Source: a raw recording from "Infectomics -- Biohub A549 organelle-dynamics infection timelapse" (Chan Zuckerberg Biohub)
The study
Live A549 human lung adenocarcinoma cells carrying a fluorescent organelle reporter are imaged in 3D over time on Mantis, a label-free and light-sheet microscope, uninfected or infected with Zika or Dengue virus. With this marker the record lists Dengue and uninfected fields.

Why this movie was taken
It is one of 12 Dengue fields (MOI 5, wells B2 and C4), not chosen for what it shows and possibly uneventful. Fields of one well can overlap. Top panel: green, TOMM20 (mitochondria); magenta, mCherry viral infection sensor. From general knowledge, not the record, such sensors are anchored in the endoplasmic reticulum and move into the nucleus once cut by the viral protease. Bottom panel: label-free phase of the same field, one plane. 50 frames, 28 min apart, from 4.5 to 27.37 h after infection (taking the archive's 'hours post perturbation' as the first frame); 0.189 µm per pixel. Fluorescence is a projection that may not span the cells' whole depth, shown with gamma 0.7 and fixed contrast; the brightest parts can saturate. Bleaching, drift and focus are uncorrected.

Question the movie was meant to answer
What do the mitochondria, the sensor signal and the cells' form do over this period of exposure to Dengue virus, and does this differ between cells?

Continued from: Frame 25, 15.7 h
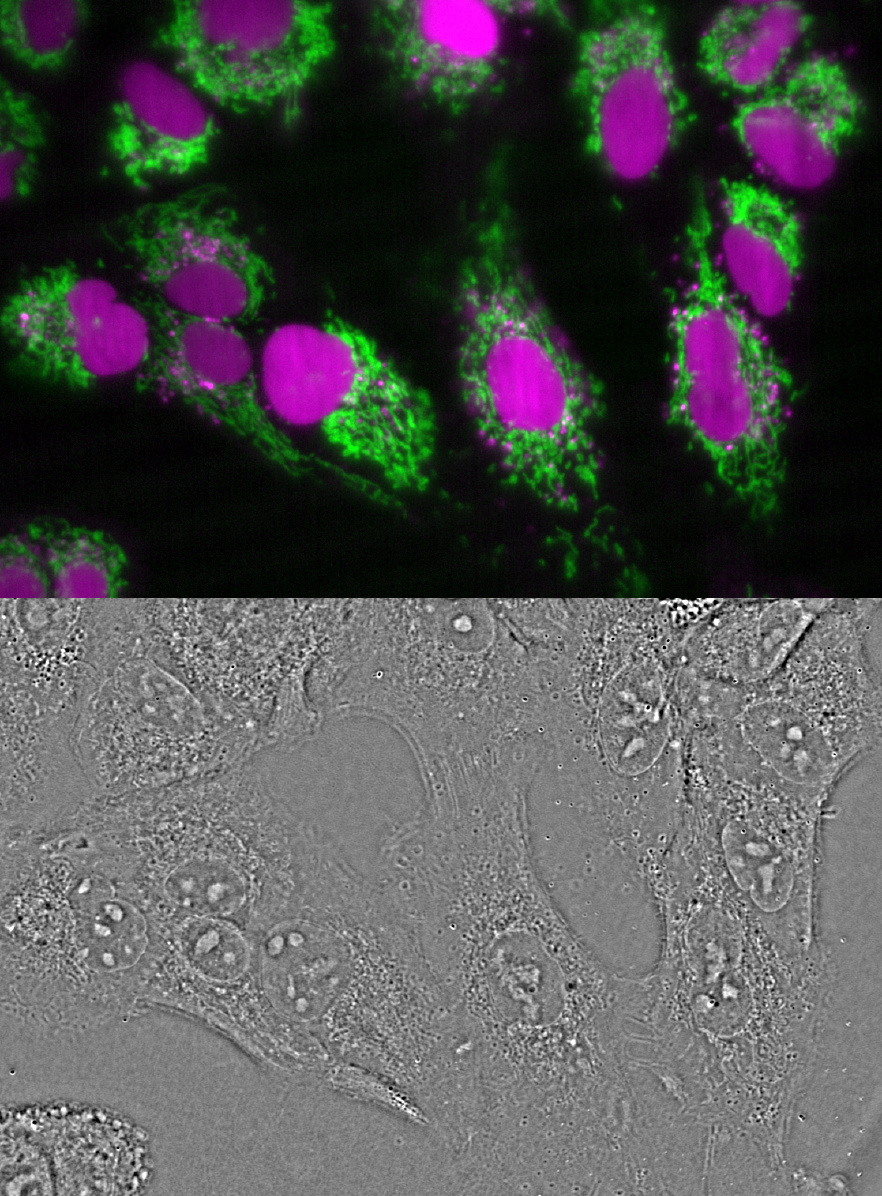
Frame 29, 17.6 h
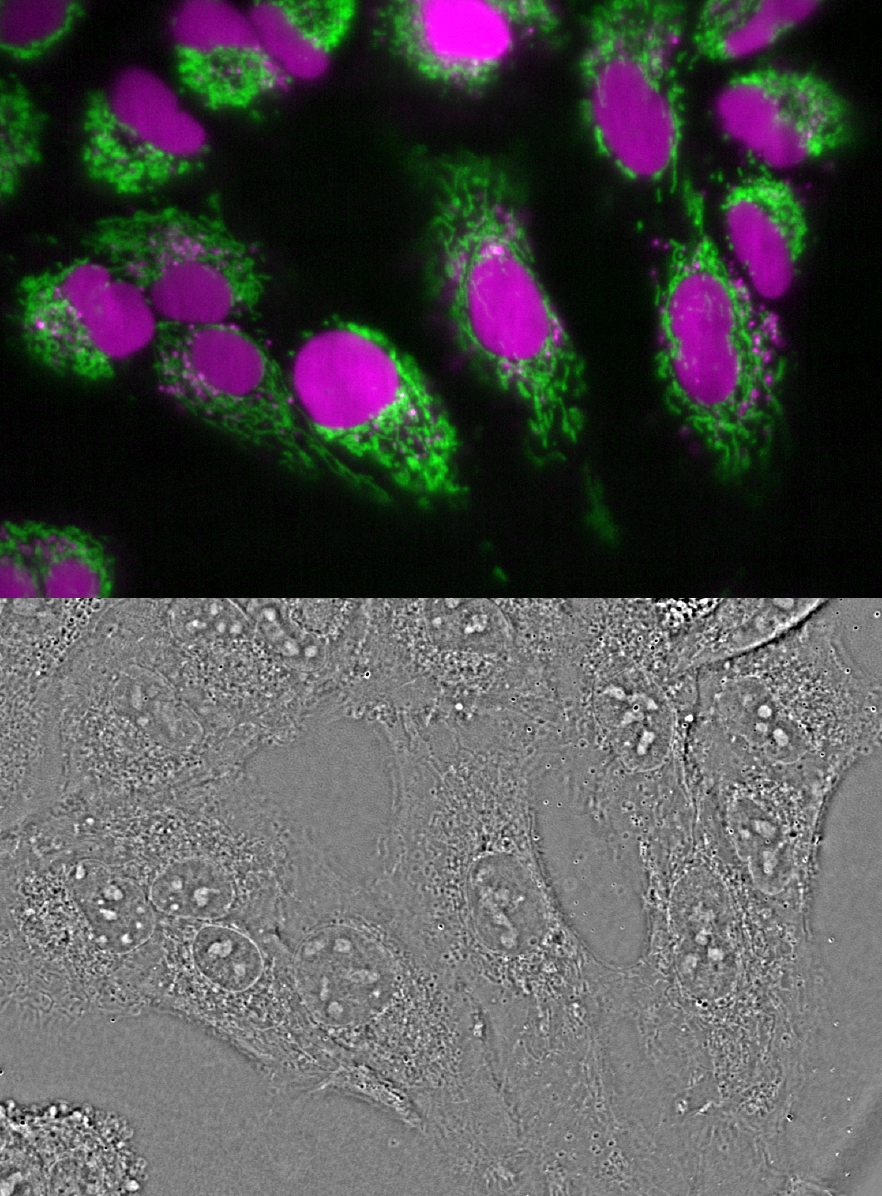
Another cell, at the upper-left edge, divides within about an hour, so division continues in a population where nuclear mCherry is widespread. It is flat with an intact nucleus at 15.7 h. By 16.2 h it has rounded up, lost its nuclear mCherry compartment and dispersed its mitochondria. Two daughters are present at 16.6 h, and by 17.6 h both have nuclei flanked by mitochondria, so mitochondria are rapidly inherited and regrouped.

The central cell moves up into free ground: its nucleus advances and its mitochondria shift ahead of it, while a thin tail trails behind, consistent with actomyosin-driven translocation. Threads over its nucleus from 17.1 h are probably mitochondria lying above or in a groove.

The former dark pair's nuclei shift apart and their networks look more separate, favouring two cells. They remain dimmer than their round-nucleus neighbour, whose mCherry stays strong while its mitochondria wrap further around its nucleus. Mitochondria remain thread-like, without general fragmentation, even in strongly mCherry-positive cells.

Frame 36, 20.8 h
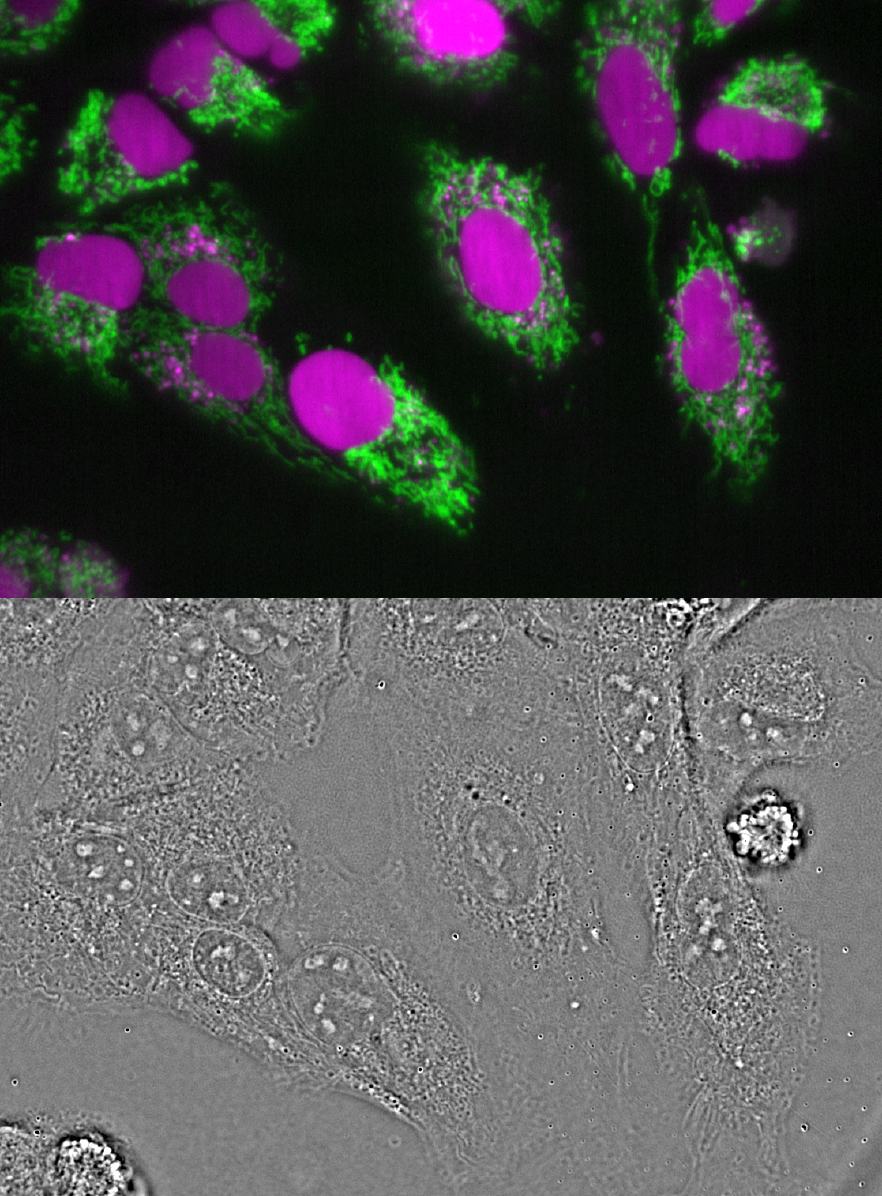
A daughter of the 7.8 h division, the one with the notched nucleus, collapses about 12.6 h after its birth, most likely by apoptosis. It is flat until 19.9 h, with nucleoli and a smooth nuclear envelope, so it shows no sign of prophase. By 20.4 h it has pulled in and blebs violently, and by 20.8 h it is a small, knobbly ball with clumped mitochondria and dim, diffuse mCherry. Its nucleus is still distinct as blebbing starts, which fits caspase-driven actomyosin contraction followed by nuclear leakage, though re-spreading would refute death. Its sister carries similar nuclear mCherry and stays flat, so this signal does not predict collapse, and a viral cause is unproven for this cell. The lower-left cell also bears a dense, blebbed body.

The central cell withdraws mitochondria from its tail into a compact network around its nucleus, while thin lamellae fill the neighbouring gap: this is reorganisation, not cell shrinkage. Its mitochondrial segments still average about 2 µm, as they did when the cell was more extended, so compaction has not come with clear fission.

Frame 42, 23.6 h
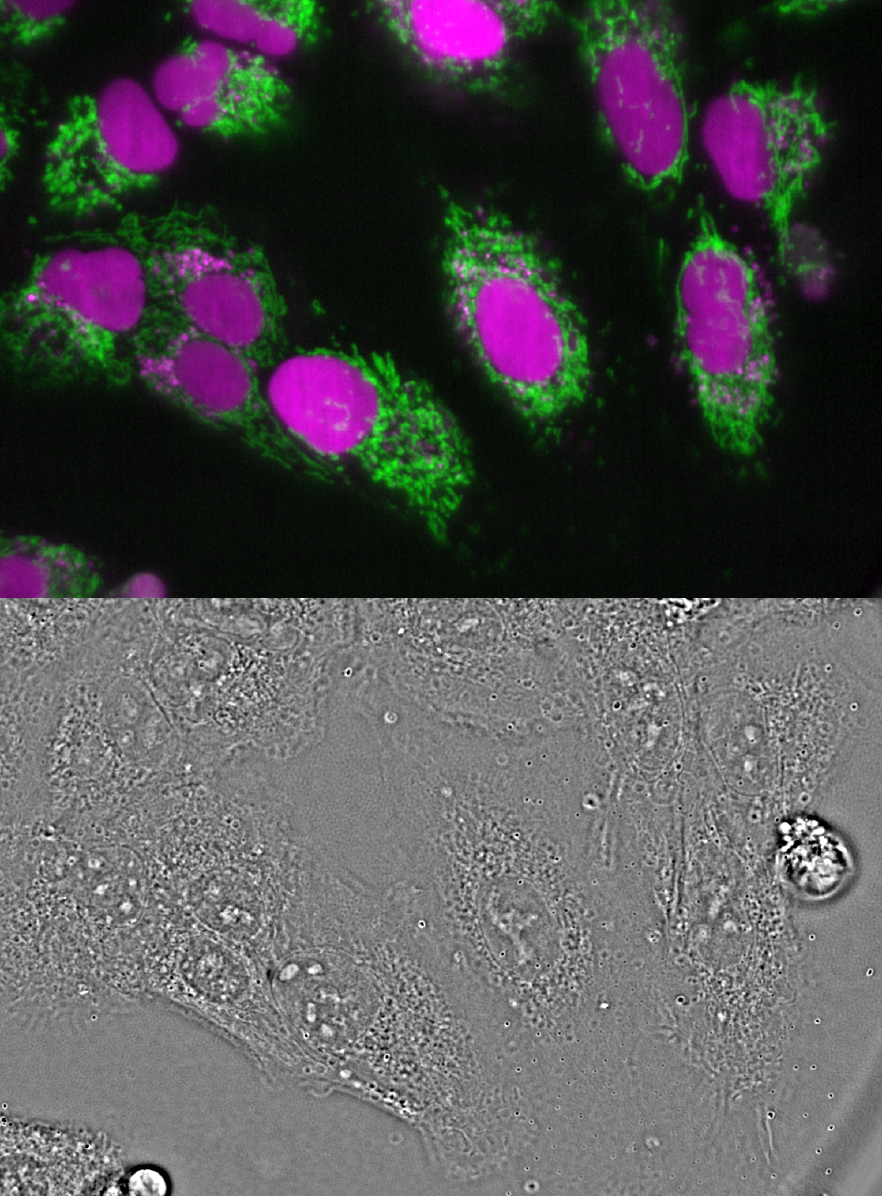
The collapsed cell fails to re-spread for nearly three hours, which strengthens the death reading. Most of its TOMM20 signal is gone by 21.3 h, and by 23.6 h a smooth blister bulges from its granular body, probably secondary necrosis as the membrane fails. The blebbed body at lower left likewise ends as a smooth, mCherry-containing sphere, while the cell beside it stays flat with a distinct nucleus.

The central cell keeps its compact network, and its nuclear mCherry holds steady, so sensor cleavage and release may be near their limit there. Mitochondrial segments still average about 2 µm in this cell and in its round-nucleus neighbour, also strongly mCherry-positive, as they did before 16 h; the narrow cell carries longer threads, about 2.6 µm. The cells therefore differ in mitochondrial form, but a progressive fission linked to infection is not shown.

The upper-right cell swings its mitochondria from above its nucleus to beside it as the nucleus turns, probably by dynein and actomyosin. The narrow cell's mitochondrial tail breaks up and largely withdraws. The former dark pair remains among the dimmest, with sensor puncta clustered beside their nuclei.

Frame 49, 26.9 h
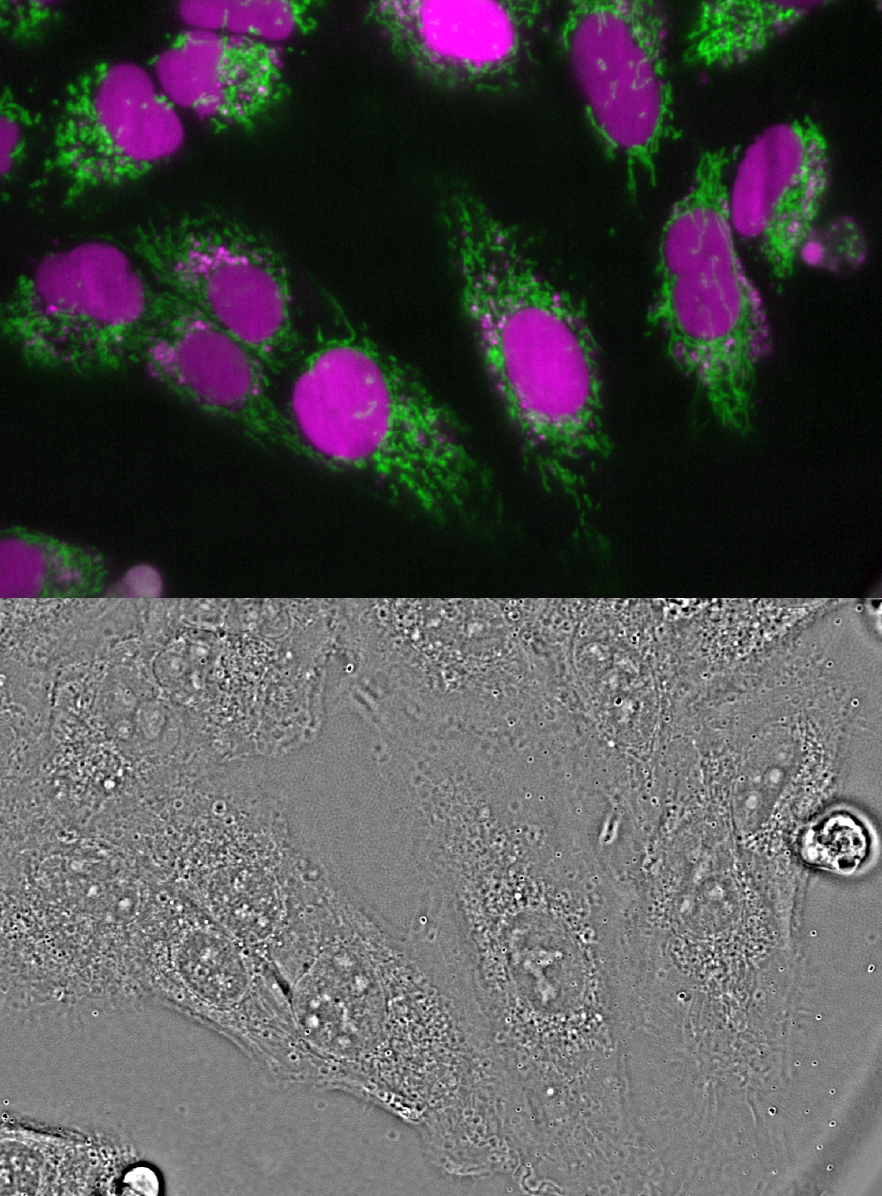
The strongly mCherry-positive cells remain motile and attached, so any viral protease activity has not yet caused general collapse. The central cell reverses its earlier compaction: mitochondria re-enter processes at both ends, mainly from 25.0 h, while its nucleus advances downward. Microtubule transport and actomyosin probably drive this, so the compaction was reversible. Its mitochondria now look slightly shorter, about 1.7 µm per segment on average against about 2 µm earlier, while those of its round-nucleus neighbour are unchanged as they spread into its advancing end. A small shift towards fission is possible in one cell, but fading TOMM20 and focus could also shorten the visible pieces.

The lower-right cell takes the opposite direction, filling an upward process with mitochondria as its nucleus follows. Long threads cross that still-waisted nucleus, and the narrow cell regains a thin mitochondrial tail. Nuclear mCherry shows no further rise. The upper member of the former dark pair now equals the far-left, narrow and lower-right nuclei, which have dimmed, while its lower member stays weakest.

The collapsed cell never re-spreads. Its remnant keeps only speckled TOMM20, with mCherry concentrated in one globule, probably a condensed fragment; this further supports death.

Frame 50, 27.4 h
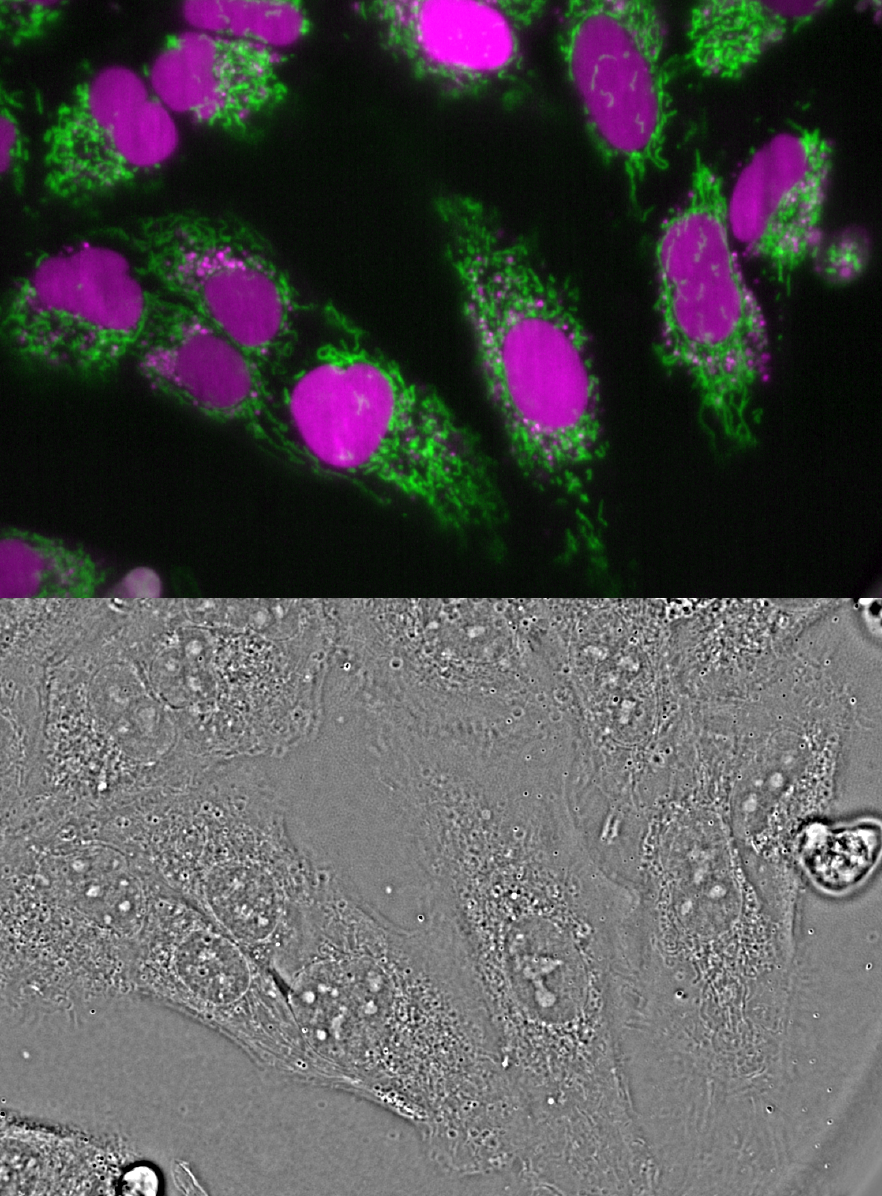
The cells end this interval still attached and remodelling, with no sudden viral effect. Nuclear shape proves changeable: the round-nucleus cell acquires a notch with mitochondria curled against it, while the lower-right nucleus keeps its waist, with mitochondria along its indented side. Cytoskeletal forces probably dent and release these nuclei, and uninfected cells also include lobed ones, so notching is a poor infection marker.

The long threads over the lower-right nucleus now appear as shorter pieces, through fission or because segments left the projected depth, while longer threads persist in its lower process. The central cell keeps short mitochondria, including a sparse file in its tail. The dead remnant loses its spherical outline and bright mCherry globule, probably through rupture or detachment, although movement out of depth is possible.

Nuclear mCherry shows no clear rise and is weakest in the lower member of the former dark pair. Its earlier accumulation fits uneven sensor cleavage, because uninfected nuclei stay darker than their cytoplasm to the same time. Individual divisions and deaths still cannot be assigned to Dengue, since a single field holds too few of them.

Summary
Dengue translates and copies its RNA on ER membranes, and its NS2B-NS3 protease should release mCherry from the sensor into the nucleus. At 4.5 h, these A549 cells hold mostly punctate mCherry with weak nuclear signal. Nuclear mCherry rises gradually from about 7 h, is strong in most cells by 13.8 h, then levels off or drifts down. A cell at the upper edge saturates from about 12 h. The former dark pair lags; by 27.4 h its upper member equals several neighbours and its lower member is dimmest.

Cells keep crawling, spreading and repositioning mitochondria throughout. Three complete division near 7.8, 12.0 and 16.6 h, mixing nuclear and cytoplasmic mCherry at mitosis and passing mitochondria to both daughters. The elongated cell loses its nucleoli at 13.4 h and rounds up at 13.8 h, so it probably divides too, though its daughters cannot both be followed. A daughter of the first division collapses at 20.4 h and never re-spreads, so it probably died by apoptosis, while its sister, with similar mCherry, survives; a blebbed body at lower left probably also died. Mitochondrial networks persist, with only slight late shortening in the central cell.

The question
Largely answered for the sensor, partly for the rest. Frames at 4.5, 9.6 and 13.8 h show nuclear mCherry rising in non-dividing cells at different rates. Two uninfected sensor fields show no such rise: at 27.4 h their nuclei are still darker than their cytoplasm, whereas here nuclei outshine it. A second Dengue field of the same well shows the rise again, so it goes with exposure and most likely reports cleavage, although one infected and one uninfected well were compared. Mitochondria move with each cell's migration and stay largely thread-like. Visible segments average about 2 µm from start to finish, as in the uninfected fields, so no general fragmentation is detected by 27.4 h, although reduced mitochondrial fusion has been reported in Dengue-infected A549 cells at 24 h (PMC4696832). Most cells remain flat and attached. Division (12.0, 16.6 h) and probable death (20.4–23.6 h) are individual events here; the second Dengue field holds about eight blebbed bodies by the end, against one transiently blebbing cell seen late in the uninfected fields, so death may be beginning. Infection status per cell is not known, and projection depth affects apparent mitochondrial length.

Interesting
1. Nuclear mCherry rises early in nearly every cell, then levels off. Since uninfected nuclei stay dark, this probably means near-synchronous infection that uses up cleavable sensor; nuclear enlargement and bleaching could add to the plateau. I am confident of the rise and its link to exposure, less of why it stops. Test it with an uncleavable sensor, a protease inhibitor and NS3 staining after imaging.

2. Nuclei gain and lose notches, often with mitochondria against the dent (9.6, 13.8, 27.4 h). Microtubules and actomyosin near the centrosome may indent a soft nucleus. I am confident that notch depth changes, less so of the mechanism; some waists, as in the lower-right cell, persist throughout. Image lamin, tubulin and centrosomes, and acutely disrupt microtubules or myosin.

3. The two slowest nuclei to brighten keep a cluster of mCherry puncta beside them (20.8, 27.4 h). Sensor may be diverted to lysosomes, or uncleaved sensor may be retained in a membrane compartment; low expression could equally explain dim nuclei. The clustering is clear, but the link is speculative. Co-image LAMP1 and ER markers, and compare total sensor with nuclear fraction across many cells.

